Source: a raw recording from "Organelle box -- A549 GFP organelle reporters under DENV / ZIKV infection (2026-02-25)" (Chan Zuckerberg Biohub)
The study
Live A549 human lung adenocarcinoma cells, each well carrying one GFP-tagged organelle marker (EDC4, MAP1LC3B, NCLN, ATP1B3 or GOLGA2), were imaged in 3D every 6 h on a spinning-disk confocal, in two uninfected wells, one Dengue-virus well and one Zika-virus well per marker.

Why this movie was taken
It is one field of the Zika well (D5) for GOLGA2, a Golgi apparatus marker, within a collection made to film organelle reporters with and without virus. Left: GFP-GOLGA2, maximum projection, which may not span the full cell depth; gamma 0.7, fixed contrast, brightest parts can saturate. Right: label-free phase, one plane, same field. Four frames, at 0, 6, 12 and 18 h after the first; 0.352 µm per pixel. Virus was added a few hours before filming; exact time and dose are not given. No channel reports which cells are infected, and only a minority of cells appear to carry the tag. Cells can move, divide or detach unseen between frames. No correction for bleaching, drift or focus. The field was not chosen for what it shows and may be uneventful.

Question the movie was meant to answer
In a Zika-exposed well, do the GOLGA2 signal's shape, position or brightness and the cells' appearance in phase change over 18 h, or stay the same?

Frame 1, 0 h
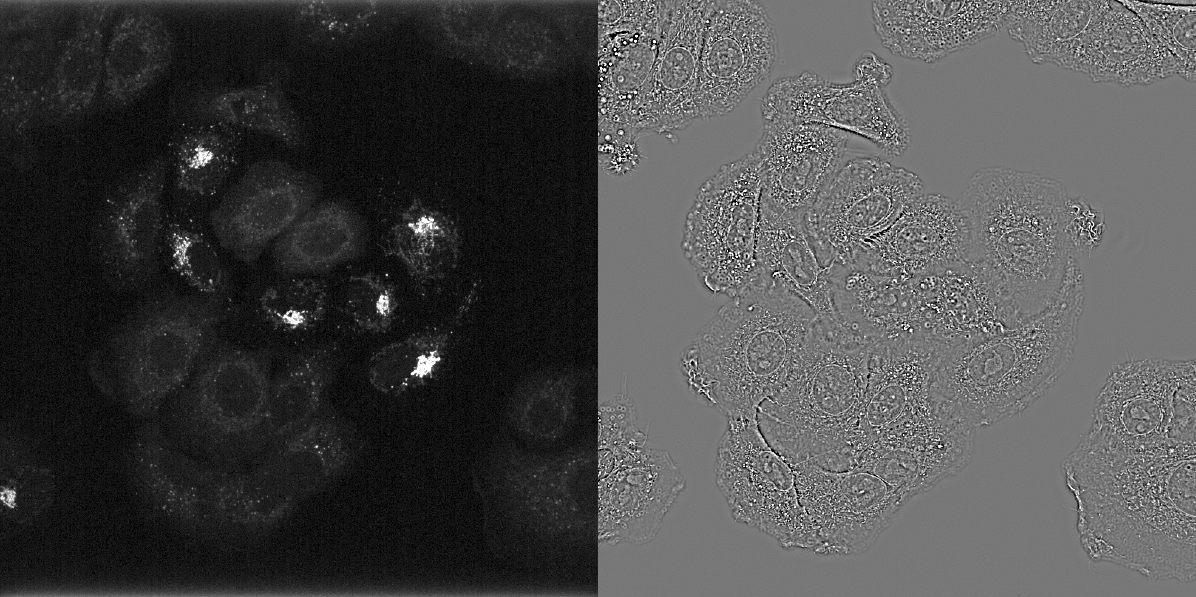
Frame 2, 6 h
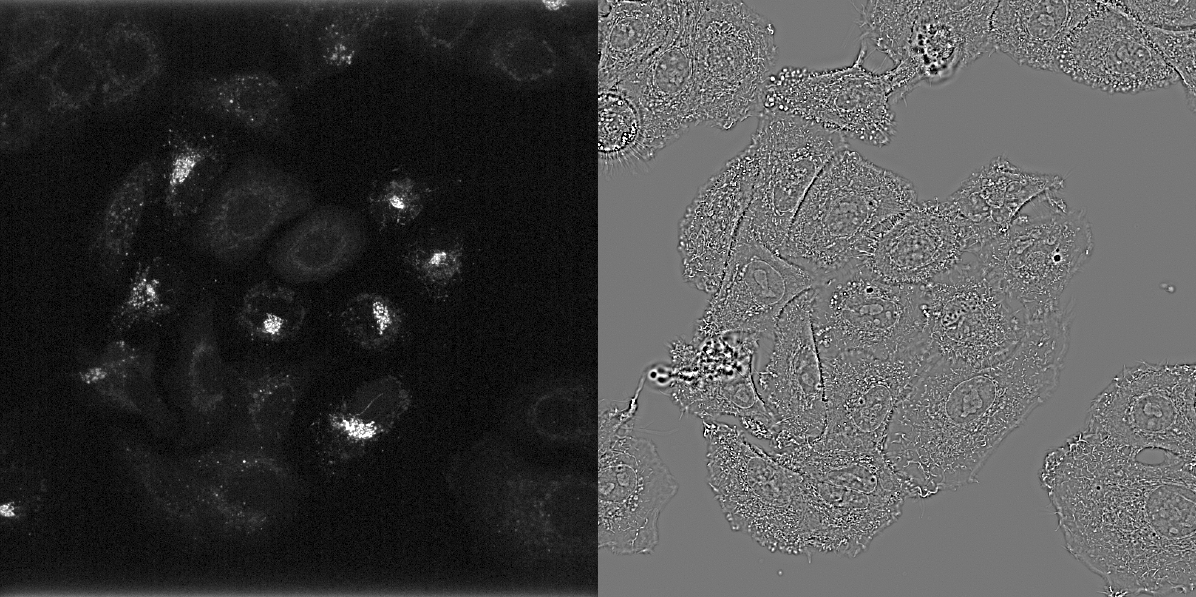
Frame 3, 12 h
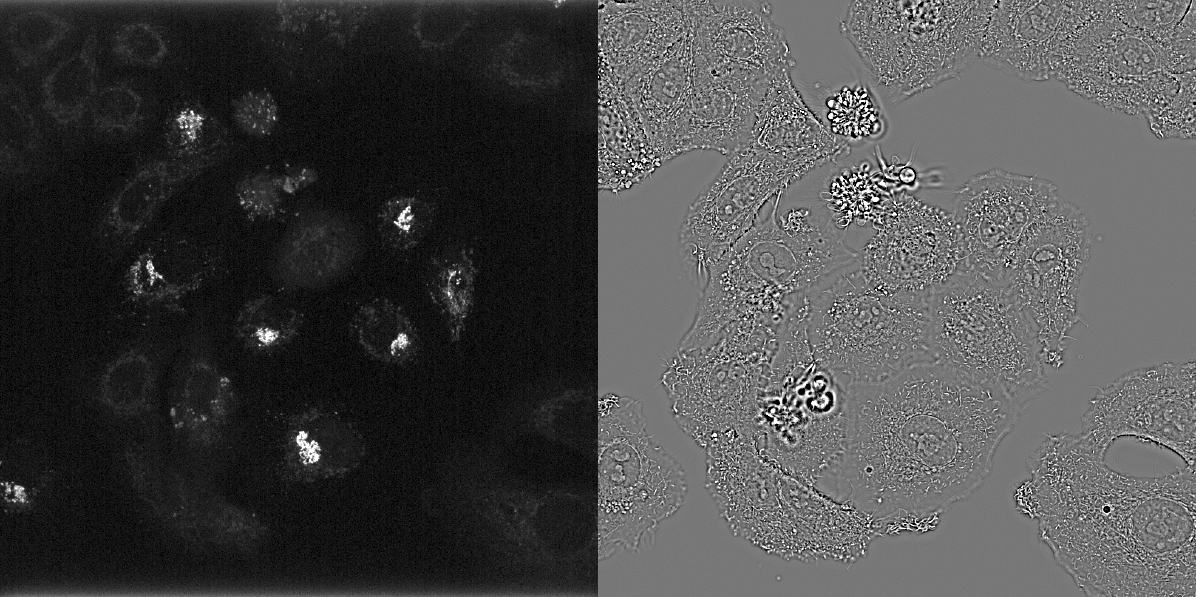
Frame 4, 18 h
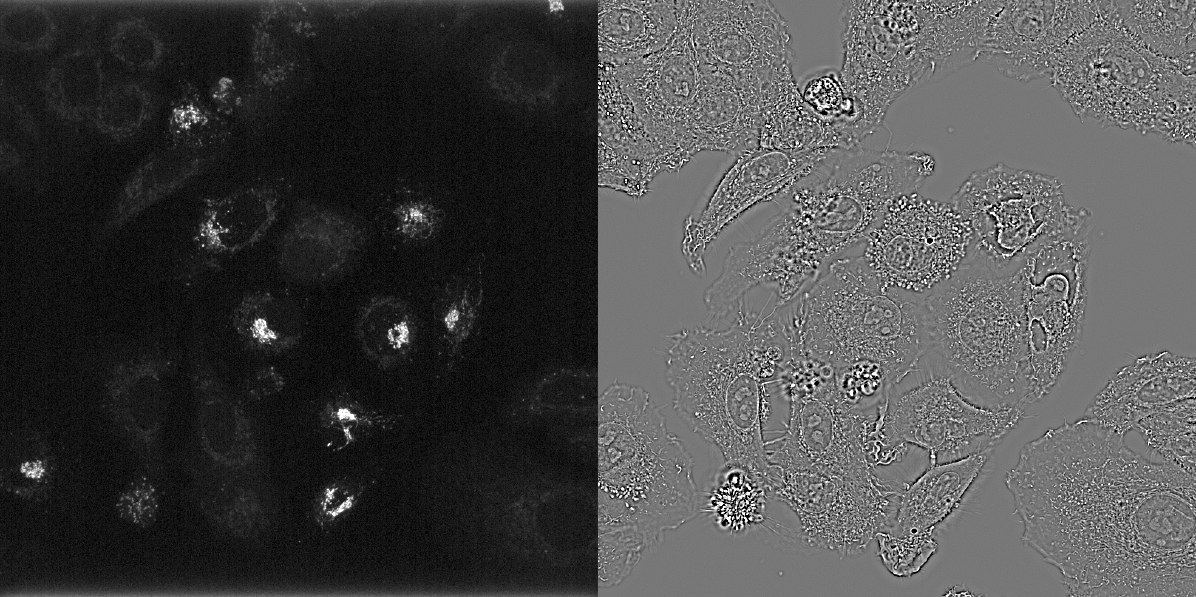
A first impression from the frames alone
A look-alike neighbour pair fails in sequence: one collapses, then the other turns granular. Frames: at 0 and 6 h the two cells lie side by side with similar diffuse signal, dark nuclei and no bright Golgi cluster. At 12 h a blebbed body stands where one was spread. At 18 h the other is still spread but densely granular in phase, and its dark nucleus is harder to make out against the haze. Inference: they may be sisters sharing an inherited state, or neighbours sharing an infection, with granularity as a stage before collapse. Contact with the dying neighbour could also stress the second cell. The notes list both events separately and do not link them.

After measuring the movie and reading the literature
Neighbouring cells change in turn; link unproven
In a Zika-exposed well, one of two similar neighbouring lung cells was replaced by a blebbed body by 12 h and the other was coarsely grainy by 18 h, but this is one pair, and the surroundings of ten dead cells did not become consistently rougher, so the two events may simply be side by side.

What speaks against a link comes first. Around ten new blebbed bodies in infected fields, live surroundings were not consistently rougher after the death: they ranked at the 0.75 quantile before, 0.53 at and 0.63 after (median). In this field a second cell, away from the body, roughened as much as the neighbour did (40.7 to 54.4; 44.2 to 54.4), while five others changed little. Similar coarseness occurs in uninfected wells, including one spread, beaded cell. Infection, kinship and later fate cannot be tested here.

What is seen is one pair. At 0 and 6 h the two cells share a dim haze (16.7 and 15.8, then 10.1 and 11.0), dark nuclei and no Golgi cluster. By 12 h a blebbed body stands at the first cell's place, with GFP in a box round it (60,000) near that cell's 6 h total (69,000); that it is the same cell is inferred. The other stays spread while phase texture goes from 40 at 6 h to 44 and then 55, with beads reaching its edge and a visible nuclear outline. Its nuclear contrast in GFP was lowest at 12 h and partly back by 18 h, so it does not follow the granularity, contrary to the first reader's impression.

Could the imaging make this? The GFP projection and the single phase plane can alter nuclear contrast and texture if a cell thickens, and resizing and display gamma affect brightness. They would not produce the blebbed body. Sharp beads and five unchanged neighbours argue against focus alone. The early haze loss is field-wide.

Beading may precede collapse sometimes: two by-eye cases fit. Against it, the first cell of the pair was not granular 6 h before collapse (38.7), and one beaded cell in another Zika field seems to persist for 18 h. A's own surroundings did rank high after its death (0.94), so a local effect for this pair is not excluded.

Blebbed bodies occurred in four of four infected fields and none of two uninfected, with one well per virus. Blebbing in Zika-infected A549 cells is in print (PMC7349056), as is rounding from about 24 h (PMC9431523) and shared death mode of sister A549 cells under a toxin (PMC6039982). I read this as two degenerative events side by side; only the description of one pair is new. Frames every few minutes, past 18 h, with an infection stain would decide it.

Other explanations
1. Shared infection or local spread (about 0.2). For: blebbed bodies in infected, not uninfected, fields opened. Against: no infection readout; no consistent rise around 10 bodies.

2. Sisters with a shared state (about 0.07). For: adjacency and near-equal haze; sister A549 cells tend to share death modality under a toxin (PMC6039982). Against: no division filmed; the haze is generic.

3. Contact stress from dying A (about 0.08). For: the body touches B at 12 h and B is coarser then and later. Against: checks as above.

4. Optical only (about 0.05). For: single phase plane; B may have contracted and thickened. Against: beads are sharp to the edge and five other cells in the frame did not change.

Granularity as an obligate stage before collapse: not supported. Against: A itself was not granular at 6 h (38.7, below B), and the ZIKV_8 beaded cell seems to persist. For a possible stage: the two by-eye cases. A short stage between frames is not excluded.

Granularity as specific to infection: not supported. B's 55.5 is not above the coarsest uninfected discs (56.4, a rounded cell; 55.6, 55.1), and uninfected1_2 at 0 h (180,459) is a spread beaded cell at 53.7. Areas at or above 55 are rarer in uninfected frames (0 to 0.2% of positions) than in infected ones (0 to 9%), but the infected values include dead bodies.

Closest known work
Nearest, PMC7349056 (passages opened): Zika-infected A549 cells with shrinkage and membrane blebbing; marked death in RIG-I knockouts over days, little confluency loss in wild type. Same: cell line, virus, blebbing. Differs: later times, no neighbour or sequence analysis.

PMC9431523 (passages opened): impedance of Zika-infected A549 falls from about 24 h with cell rounding, dose-dependent. Population readout.

PMC6039982 (passages opened): sister A549 cells under yessotoxin tend to share death modality. Known pedigrees, toxin.

PMC7210108 and PMC11308913 (abstracts only): beaded apoptopodia in apoptotic monocytes, with influenza virus; apoptosis-induced ERK waves in MCF10A. Other cells and readouts.

Left as new: only the description of one pair changing in turn; no general link.

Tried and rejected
A Laplacian bead counter failed its positive control: 2 spots in cell B at 18 h, where beads are plainly visible. Not used. A low dead-body threshold flagged 20-44 regions per frame; replaced. Masked disc RMS under-measured B, about 46, because the mask can cut away coarse parts; it was replaced by unmasked cell-sized ellipses, which do recover B (55.5) and blebbed bodies (72) as positive controls. Only one neighbour-distance band was tested. Tests that could not be run: infection state, lineage, caspase activity, frames between or after those given.

